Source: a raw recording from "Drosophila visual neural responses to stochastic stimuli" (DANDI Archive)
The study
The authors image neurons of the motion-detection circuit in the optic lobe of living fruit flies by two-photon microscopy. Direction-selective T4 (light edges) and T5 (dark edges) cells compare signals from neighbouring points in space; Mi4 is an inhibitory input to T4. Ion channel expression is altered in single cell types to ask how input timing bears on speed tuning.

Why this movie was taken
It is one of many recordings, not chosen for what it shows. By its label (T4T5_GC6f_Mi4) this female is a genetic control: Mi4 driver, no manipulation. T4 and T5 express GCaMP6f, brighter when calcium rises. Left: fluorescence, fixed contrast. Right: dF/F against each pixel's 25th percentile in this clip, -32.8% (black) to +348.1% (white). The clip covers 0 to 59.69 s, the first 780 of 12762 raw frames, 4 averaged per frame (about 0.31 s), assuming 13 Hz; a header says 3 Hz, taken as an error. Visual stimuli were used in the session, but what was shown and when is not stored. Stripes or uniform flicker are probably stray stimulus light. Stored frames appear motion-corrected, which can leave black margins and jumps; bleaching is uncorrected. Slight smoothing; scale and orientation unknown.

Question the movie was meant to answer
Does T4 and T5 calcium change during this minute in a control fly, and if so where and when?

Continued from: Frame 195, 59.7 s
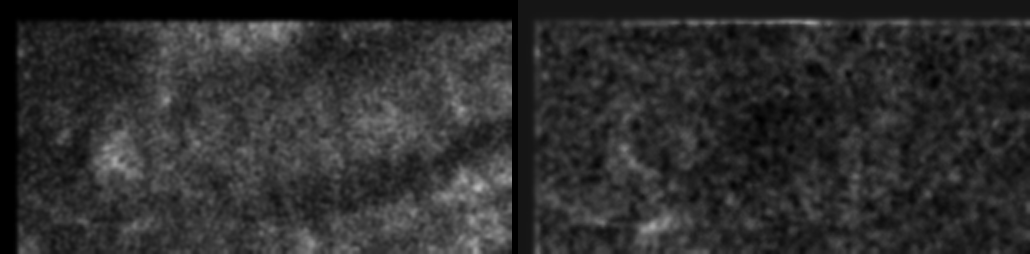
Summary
T4 and T5 compare signals from neighbouring points in space; in other work, excitation combined with delayed inhibition, including from Mi4 onto T4, makes them selective for moving light and dark edges respectively. Here their GCaMP6f-labelled processes rested near baseline until about 8.6 s, then responded in five local bouts.

A uniform glow, equal in bright and dim tissue and so probably stray display light, rises with the first, third and fifth bouts and falls during the second and fourth. The rising bouts open in the same mid-band cells. The first (8.6 to 14.2 s) then swept from the curved neurite's end of the main band to a branched arbor at the other; the third (32.9 to about 39 s) swept the opposite way. The second (20.6 to 28 s) moved toward the arbor end before its order broke down, and the fourth (46.5 to 48.6 s) moved back toward the neurite end. The fifth (57 s onward) is cut off. Between bouts the cells rested whether the glow was high or low.

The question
Yes: calcium changes in this control fly, and the movie shows that clearly. Responses are confined to patches, arbors and thin neurites in both bands; 12.6 s is the clearest frame, 24.6 s shows a weaker paired response, and 0.0 and 43.7 s show rest. Onsets fall near 8.6, 20.6, 32.9, 46.5 and 57 s. Three other control flies start bouts at similar times, mostly within two seconds of these, so a shared stimulus probably sets the timing. The field-wide dF/F of roughly 30% from about 12 to 22 s and 37 to 48 s should not be read as calcium. The glow suggests light edges (T4) for bouts one, three and five and dark edges (T5) for two and four, but without stimulus records this is an inference; layers, directions and speeds are not identified. One control cannot show what Mi4 contributes.

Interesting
1. Sites on both sides of the dark strip respond together, with thin processes between them (12.6, 24.6, 46.8 s). They may be two compartments of the same cells. Moderately confident; sparse labelling or activating single cells while imaging both bands would test it.

2. The main sweeps of bouts one and two run one way along the band and those of three and four the other. Similar reversals occur in three other controls. Light then dark edges moving one way, then both moving back, across a retinotopic map would explain this. Moderately confident; stimulus logs and receptive-field mapping would test it.

3. The curved neurite was strong for about 0.6 s in the first bout, when the sweep began there, and about 1.5 s in the third, when the sweep ended there. Direction-dependent drive or inhibition, slower motion or focal drift could explain this. Low confidence; repeated edges at set speeds and directions with a second, calcium-insensitive fluorophore would separate these, and silencing Mi4 would test inhibition if the process is T4.

